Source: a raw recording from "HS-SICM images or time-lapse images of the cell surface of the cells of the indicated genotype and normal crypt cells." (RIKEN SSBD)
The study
The authors use high-speed scanning ion conductance microscopy (HS-SICM), in which a glass nanopipette maps surface height point by point without contact or labels. They image live organoid-derived cells from normal mouse intestinal crypts, mouse intestinal tumours with different driver mutations, and human colon cancer, with one recording per condition.

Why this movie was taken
It is the AK recording (ApcΔ716 KrasG12D, mouse) in that comparison. No stimulus is recorded. The view is top-down on what is inferred to be the apical surface. Colour is relative height, by the usual convention dark brown low through gold to white high; there is no height or lateral scale, and the field is inferred to be some micrometres wide. There are 31 frames, listed as 21.1 s apart (0 to 633 s), probably interpolated from 50 x 50 scan points. Each frame appears levelled, so overall rise or fall is not shown. Frames are not aligned, so a shift of the whole pattern may be drift or cell movement. Straight vertical streaks and single-point specks are probably scan artefacts.
Question the movie was meant to answer (inferred): what does the surface of live AK cells look like, and does its relief change over about ten minutes?

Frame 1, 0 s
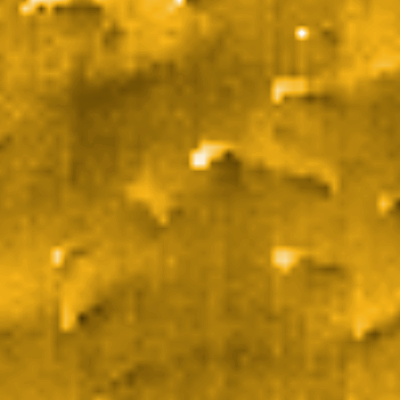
These are living intestinal tumour cells, and the pipette is reading the relief of their plasma membrane, probably on the apical side. That membrane lies over an actin cortex tethered by ERM proteins such as ezrin. In normal enterocytes, bundled actin raises it into microvilli, while branched actin can build folds and ruffles, and myosin tension and membrane traffic reshape it. In AK cells, truncated Apc leaves β-catenin signalling on, and KrasG12D keeps growth signalling active. In other Apc-mutant mouse intestinal tumours, F-actin stays along the apical face while microtubule organisation fails (PMC7860127), so a working apical cortex is likely here; what KrasG12D adds to it is a guess. No stimulus is given, so the recording tests how much the surface remodels on its own over about ten minutes.

At the start, the membrane is mostly low and gently undulating, with broad swells and a wide shallow depression rather than a dense carpet of projections. Scattered over it are a few steep, short protrusions, the tallest near the centre, and a low oblique ridge running from beside it. These could be actin-supported folds, stubby protrusions or clustered microvilli, but sampling this coarse could miss single microvilli. Several peaks have a low patch on the same side, which may be a real hollow beneath a leaning fold or pipette lag after a steep edge. One frame cannot show whether any of them is growing or retracting.

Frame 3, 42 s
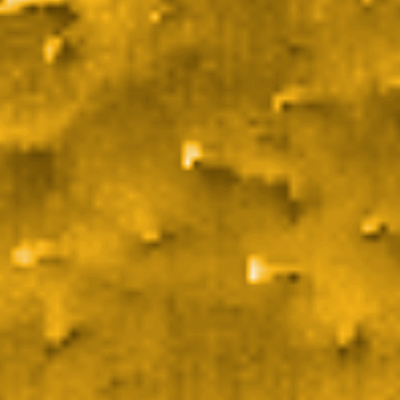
The cell keeps most of its short protrusions while reshaping the membrane around them, so the surface is active but its landmarks last at least 42 s. Nearly all peaks shift the same general way, which may be drift or cell movement. Their shifts differ, though: the central peak moves little while the one below it and to its right travels much farther. Some therefore probably slide or lean independently, unless scan distortion spaces them unevenly.

Individual folds also change. The hooked protrusion above and right of centre thickens by 21 s, then shrinks to a low rim, and the oblique ridge's outer end draws toward the central peak. A small protrusion appears at upper left by 21 s and persists. Actin assembly and disassembly beneath the membrane could work at this speed, with myosin pulling.

The broad depression becomes shallower while a raised shelf forms beside a new hollow at the left, perhaps local cortical bulging, though levelling could exaggerate it.

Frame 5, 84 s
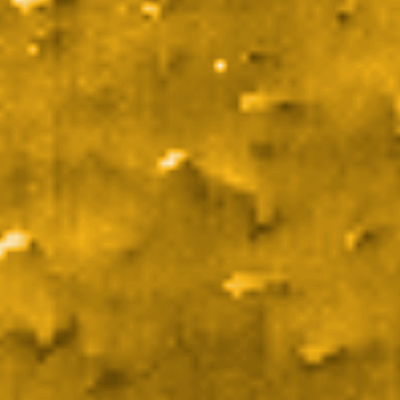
The cell keeps its main protrusions but changes their height and shape one by one, which suggests that each is supported by its own turning-over patch of actin cortex. The hooked protrusion regrows into a stout peak by 63 s, so its earlier loss was only temporary. Over the same step, the tall peak at lower right sinks, and it remains a low, elongated fold at 84 s. The small one left of it flattens almost completely. These opposite changes argue against a uniform height-scale shift, although coarse sampling could still exaggerate single peaks.

The central peak elongates into an oblique crest, and the ridge beside it becomes a more continuous fold with a spur at its far end. Branched actin with myosin tension could do this, but neither is visible.

The shelf and hollow at the left largely level out by 63 s, so they were short-lived undulations or partly levelling effects. Most landmarks again move left, by unequal amounts, leaving shared drift or cell movement plus local motion most likely.

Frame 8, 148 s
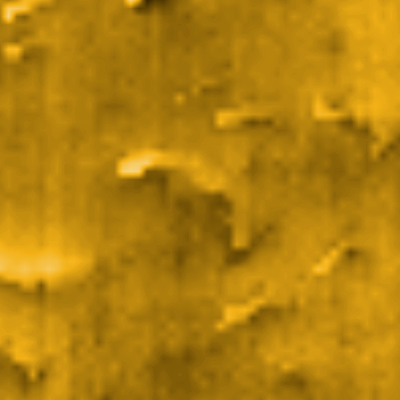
The cell is now organising its scattered relief into longer folds. The central peak broadens by 106 s, then extends into a crest that joins the neighbouring ridge by 127 s, and at 148 s the two form one arched fold ending in a longer spur, over a deeper hollow. Branched actin spreading along the fold's base could drive this, or cortical contraction could buckle the membrane.

At the left, a faint swell gains a distinct margin at 106 s and steepens into a tall, broad ridge by 148 s. This stepwise growth makes a real bulge or advancing ruffle more likely than levelling alone, although the shelf seen earlier was transient.

Elsewhere, folds turn over separately: the low bump at lower right flattens, the small protrusion above it nearly disappears and then returns as an oblique ridge, and an angular fold appears at upper right within the last 21 s. Landmarks mostly move left and downward by unequal amounts, so drift or cell movement still overlies local remodelling.

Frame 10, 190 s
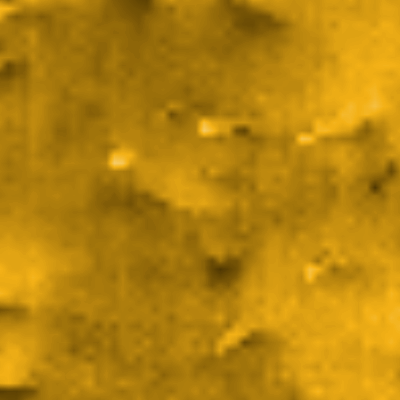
The cell does not keep the long arched fold it built: the fold relaxes into a broad, low swell, so the arch was a passing state rather than the start of lasting reorganisation. By 169 s its middle has spread into a shelf and its spur has widened. By 190 s the shelf is lower and the spur has nearly merged with the surface, while a hollow persists beyond its tip. Only the arch's far left end stays tall, as a compact peak. The fold's actin support may be disassembling, or cortical tension pulling the membrane flatter, while a more stable actin core holds the peak.

The ridge at the left also lowers and broadens, as expected of a collapsing ruffle or subsiding bulge. Meanwhile, the angular fold at upper right lengthens and meets the margin of a raised region, so folds still form as others fade. The right side looks higher overall, though levelling could contribute. Most landmarks again move left and downward, but the compact peak shifts slightly upward, which uniform drift cannot explain.

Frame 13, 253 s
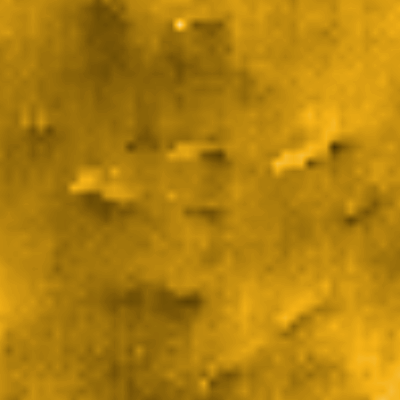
The cell repeatedly builds and flattens folds at the same site. By 211 s the compact peak and part of the fading swell have become a steep oblique ridge, so the 190 s relaxation was not final, as I had suggested. That ridge sinks to a short remnant at 232 s, and a shorter, two-lobed fold stands there at 253 s. Perhaps actin remains anchored there between rounds of assembly, though buckling under changing cortical tension could also recur.

Other folds follow their own course. The angular fold at upper right thickens into a stout ridge, the small protrusion at lower right draws out into an oblique fold, and the hooked protrusion lowers. The hollow beyond the old spur widens and becomes shallower. A tall peak at the right edge vanishes by 253 s although drift should carry it into view, so it probably retracted.

Landmarks now move left and downward fairly consistently, the lower ones farther, suggesting drift or cell movement plus membrane stretch or scan distortion.

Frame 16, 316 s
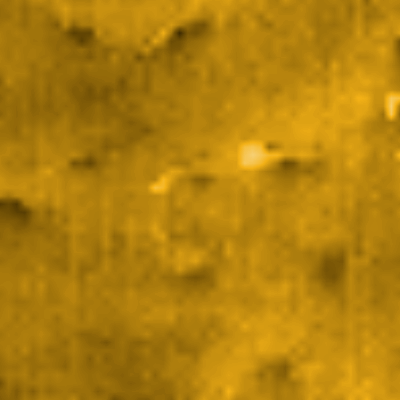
The cell concentrates one of its long folds into a compact, tall protrusion while much of its other relief sinks. The stout ridge at upper right lengthens by 274 s, then loses its outer part over the next two scans while its inner end rises and broadens, leaving by 316 s a block-like peak with a thin tail. The earlier arched fold also faded to a compact peak, so folds here may have a longer-lived actin core at one end. Myosin could be gathering the fold, or its outer actin may disassemble while the core grows.

Elsewhere, the oblique fold at lower right and the small one near the right edge flatten, leaving shallow hollows, whereas the small peak at the top extends into a low oblique fold. Growth and loss do not balance: in the membrane that stays in view, the area of steep folds roughly halves between 253 and 316 s. The cortex is therefore mostly smoothing over this minute, apart from the compact peak.

The fold that kept re-forming at the left slides out of view, so its next cycle cannot be followed. It moves about twice as fast as the shared drift, while the compact peak's inner end has hardly moved since 274 s; drift alone cannot explain that difference, though local cortical motion or scan distortion could.

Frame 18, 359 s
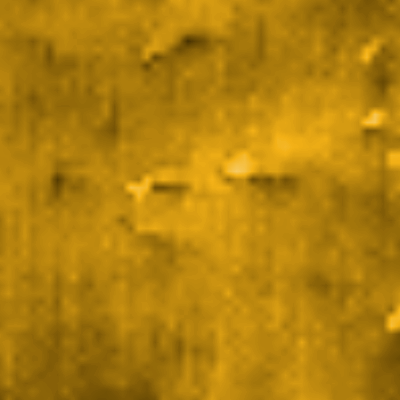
The cell is raising a broad patch of membrane between its hooked protrusion and the compact peak, so remodelling now spreads over an area as well as along narrow folds. The patch is barely distinct at 316 s. By 338 s a small hollow marks its outer corner, and by 359 s it is a low plateau with a clear edge. That corner moves farther outward than the hooked protrusion beside it, so the plateau probably expands rather than merely drifting. Branched actin pushing up a broad ruffle or a weakly tethered cortex bulging could do this; levelling may exaggerate its height.

The hooked protrusion becomes forked, and the slot beside it deepens. The compact peak loses its tail and shrinks by 338 s, then becomes a lower wedge, so its tallest state was brief although the site persists. It now moves left and downward with its neighbours, so its earlier hold was temporary. Peaks at the right edge mostly drift into view and cannot be counted as new growth.

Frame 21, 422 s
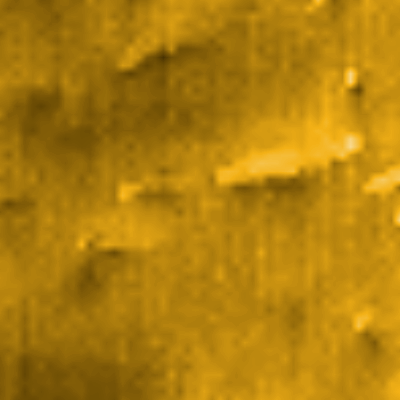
The cell builds one long fold by linking two peaks across an already raised patch of membrane. Within one scan, by 380 s, the compact peak's low wedge extends along that patch's edge to the peak near the right side. At 401 s the middle is broader and the junction lower, but at 422 s a continuous crest remains. The two ends draw only slightly closer, by less than a tenth of their separation in the linking scan, so the link must come mainly from membrane rising between them, probably through branched actin spreading from existing sites or buckling of a contracting cortex. So the compact peak was not in final decline at 359 s.

The plateau loses its crisp margin at 380 s, then re-forms and advances. By 422 s its outer corner has travelled about three times as far as the hooked protrusion and roughly one and a half times as far as most other landmarks, which strengthens the case for local expansion, as in an advancing ruffle. Meanwhile the hooked protrusion loses its fork and lowers. Shared left and downward motion still fits drift or cell movement.

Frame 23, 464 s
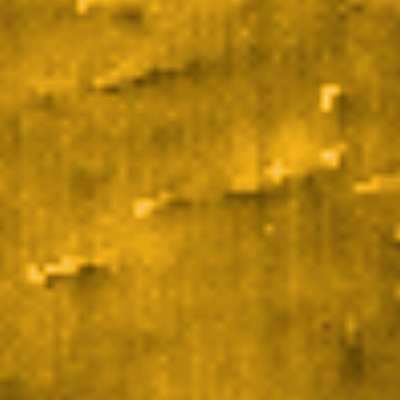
The cell breaks up the crest it had just built, so the link between its two peaks was temporary. The crest's middle broadens and lowers by 443 s. By 464 s only separate peaks and a low shelf remain, and its left end has pulled back toward the right. In living renal cells, this kind of imaging has shown microvilli joining into ridges or breaking into small isolated structures (PMC3544149), so the parts here could be clustered microvilli as well as ruffle fragments.

The plateau keeps advancing. Its outer margin sharpens into a thin crest by 443 s, and the tip runs outward by about a tenth of the field's width in that single scan, several times the shared drift; by 464 s the crest is a lobed fold. Branched actin pushing at the plateau's edge, as in an advancing ruffle, could do this.

The hooked protrusion does the opposite: it shifts rightward against the drift and rises into a compact, taller peak by 464 s. Local contraction toward the broken crest is one possible cause. The small upper-right peak vanishes and returns larger, whereas the lower-right peak sinks beside a hollow. Such opposite, rapid changes fit independently regulated cortical patches. The broad depression at upper left shallows, though levelling may contribute.

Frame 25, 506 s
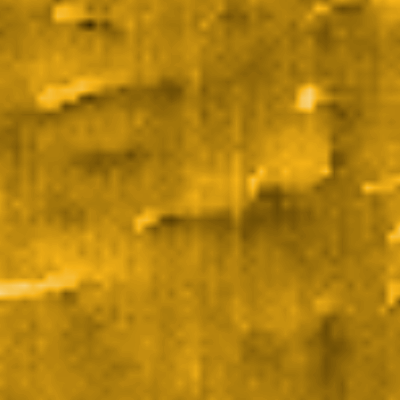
The cell turns the separate peaks left by the broken crest back into one raised area, so the break-up at 464 s was another passing phase. By 485 s the peaks merge into a thick band, and its margin continues along the low shelf to the hooked protrusion, making one nearly unbroken fold across about half the field. By 506 s the band is a broad block with a sharp side margin and only small corner peaks. Both its ends follow the general left and downward motion, so the block is not getting longer. Instead it deepens across its width, its raised area growing by more than half while its highest parts sink, as if branched actin spread behind the crest or weakly tethered cortex bulged.

The hooked protrusion nearly holds its sideways position against the drift while its peak lowers. The lobed fold at the plateau's advancing edge smooths and lengthens into a crest reaching out of view. The low fold at upper left thickens, and the small upper-right peak thins, then broadens within one scan. Remodelling therefore remains local and reversible, and steep folds now cover much more of the membrane than at 316 s, so the surface is not settling toward a flatter state.

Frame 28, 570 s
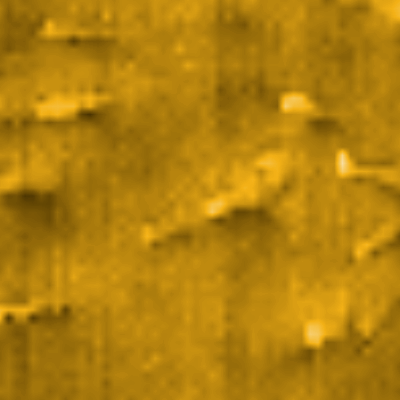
The cell lowers the broad block it had just raised, then builds a narrow oblique ridge in its place, so the widening at 506 s was not sustained. By 528 s most of the block has sunk and its right margin has pulled in; at 549 s it is low and fragmented; by 570 s a lobed ridge with higher crests than the block had stands there. Its right corner moves left and upward while its left corner moves left and downward, which uniform drift cannot explain. Sinking first fits a loss of supporting branched actin or of cortical bulging, with renewed assembly raising the ridge afterwards. Myosin may draw the margins inward, but gathering alone should heap the membrane up without that initial drop.

As this patch shrinks, the cell raises others. At lower right, a faint swell fades, then by 549 s a compact peak appears within one scan beside the hollow where an earlier peak had sunk at 464 s, and it gains a raised patch beside it. At the left, a small protrusion appears in the same scan, then gives way to a broad shelf over a deep hollow. The fold near the right edge becomes a tall peak with a tail, moving upward against the usual drift. The long lower-left crest sinks and shortens, so relief is again redistributed.

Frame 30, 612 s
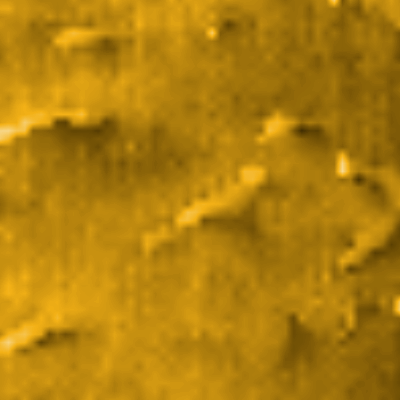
The cell narrows one patch of relief while rebuilding others, so remodelling continues without a net trend late in the recording. The lobed central ridge first thickens into a continuous fold at 591 s, then thins by 612 s to a straight crest with a compact peak at one end. Actin may be disassembling along its flanks while a denser core remains at the peak, or myosin may be gathering it.

The lower-left crest, which looked in decline at 570 s, regains height over both scans. The upper-left fold lengthens to the edge of view as the hollow beneath it spreads. Meanwhile, the new lower-right peak vanishes within one scan, leaving a hollow that deepens, while a smaller peak stands at the other end of the same raised patch at 591 s and thins by 612 s. The left shelf flattens too, so these were short-lived.

Most folds still move left and downward, but the tall peak near the right edge barely shifts as its tail fades. By 612 s a curved groove has opened below the tail and arcs toward the outer end of the oblique fold beneath, marking out a rounded lobe of membrane. This could be a curved ruffle margin, although uneven scan distortion remains possible.

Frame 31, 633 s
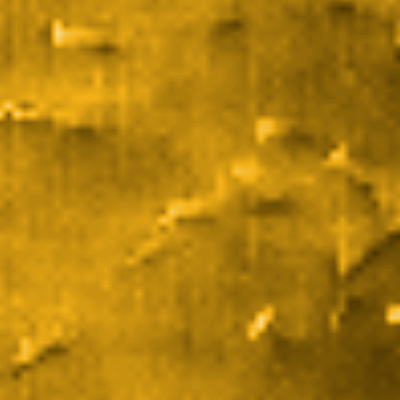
The cell is still raising and dismantling folds in the last scan, so its surface has not settled after about ten minutes. At lower right, a steep, short oblique protrusion rises within 21 s beside the hollow left by the peak that vanished by 591 s. This is the third peak beside that same slowly drifting hollow, after those at 380–443 s and 549–570 s, so residual cortical actin there may seed renewed assembly, although a neighbouring patch could have started it.

The straight central crest loses its continuity. Its compact peak remains, while the rest breaks into a lobed fold and a thin, lower tail, perhaps as actin disassembles between more stable sites. The recovery of the lower-left crest also fails to last, as it shrinks to a short peak. Near the right edge, the tall peak lowers while the curved groove below it persists. The oblique fold under the groove broadens into a wedge above a sharply lower region, though levelling and a scan streak may exaggerate this.

Across the recording, these AK cells keep a sparse relief in which shapes change within a scan or two but several sites last for minutes: the hooked protrusion can be followed from 0 s to at least 464 s, and the small upper-right peak from 338 s to the end despite nearly vanishing once. Actin turnover is a plausible driver, but height alone cannot identify it or tie it to either mutation.

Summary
The AK cell's apical-side membrane (inferred) probably lies over an actin cortex whose local assembly, disassembly and tension raise and flatten folds. It began mostly low, with a few steep protrusions (0 s). By 148 s the central peak and neighbouring ridge had joined into one arched fold, which subsided by 190 s; a steep ridge stood at its remaining end by 211 s. Relief then sank: steep folds, covering about 6% of the field at 0 s, covered about 1% at 316 s, when one fold had condensed into a compact peak. By 359 s a low plateau rose beside it, and its outer edge advanced into a long crest by 485 s, far outrunning other landmarks. A second crest linked two peaks by 380 s and broke up by 464 s. A broad block stood there at 506 s, when steep folds again covered about 5%; it sank by 528 s, and a ridge rose in its place by 570 s. At 633 s the central crest was fragmenting while a new oblique protrusion stood at lower right. Shapes changed within one or two scans, yet some sites lasted minutes. Shared motion of roughly 2% of the field per scan, left and downward, suggests drift or cell movement; by the end it had carried most of the starting membrane out of view.

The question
The movie answers this partly. AK cells show a gently undulating surface with sparse, short protrusions, oblique folds and occasional broad raised patches, rather than a resolved carpet of microvilli (0, 148, 359, 506 and 633 s). The relief clearly changes within one to two minutes, even when followed with the drift, and opposite changes in neighbouring folds rule out drift or height scaling alone. The very first and last scans mostly show different membrane, so they should not be compared fold by fold. In the companion recordings, the normal crypt cell also rearranges its folds and hollows from scan to scan, so a restless surface is not peculiar to AK; the ApcΔ716 cell looked smoother. Coarse sampling could hide single microvilli, levelling hides overall height change, and no scale allows measurement. One recording cannot show whether this behaviour is typical of AK cells or caused by either mutation.

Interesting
1. Peaks recur at one site: three rose in turn beside the same slowly drifting hollow at lower right (380–443, 549–570 and 633 s), with flat membrane between. Residual actin might seed them, or the cortex might be excitable, as in circular dorsal ruffles of fibroblasts, which form in periodic cycles (PMC4289068); chance or buckling could also do it. Confidence: moderate for recurrence, low for cause. Test: drift-corrected HS-SICM with a live actin marker, and Arp2/3 or formin inhibition.

2. Folds link and fragment (380–464 s), and a broad block sank before a narrow ridge rose there (506–570 s). SICM of living renal cells has shown microvilli forming ridges or breaking into isolated structures (PMC3544149), so these may be microvillus clusters or ruffles. The initial sinking favours lost actin support over myosin gathering alone. Confidence: fairly high for the change, low for mechanism. Test: image myosin and Arp2/3 during collapse, and inhibit each.

3. Peaks carry a hollow mainly on their lower side, in every part of the recording. The low side points elsewhere in some companion recordings, toward the right in normal crypt and the left in AKF, which argues against pipette lag of one fixed direction if the scans were oriented alike. Folds might lean together, through cortical flow or planar polarity. Confidence: low to moderate for biology, because tip tilt and scan orientation are unknown. Test: rotate or reverse the scan; a real lean should turn with the cell.

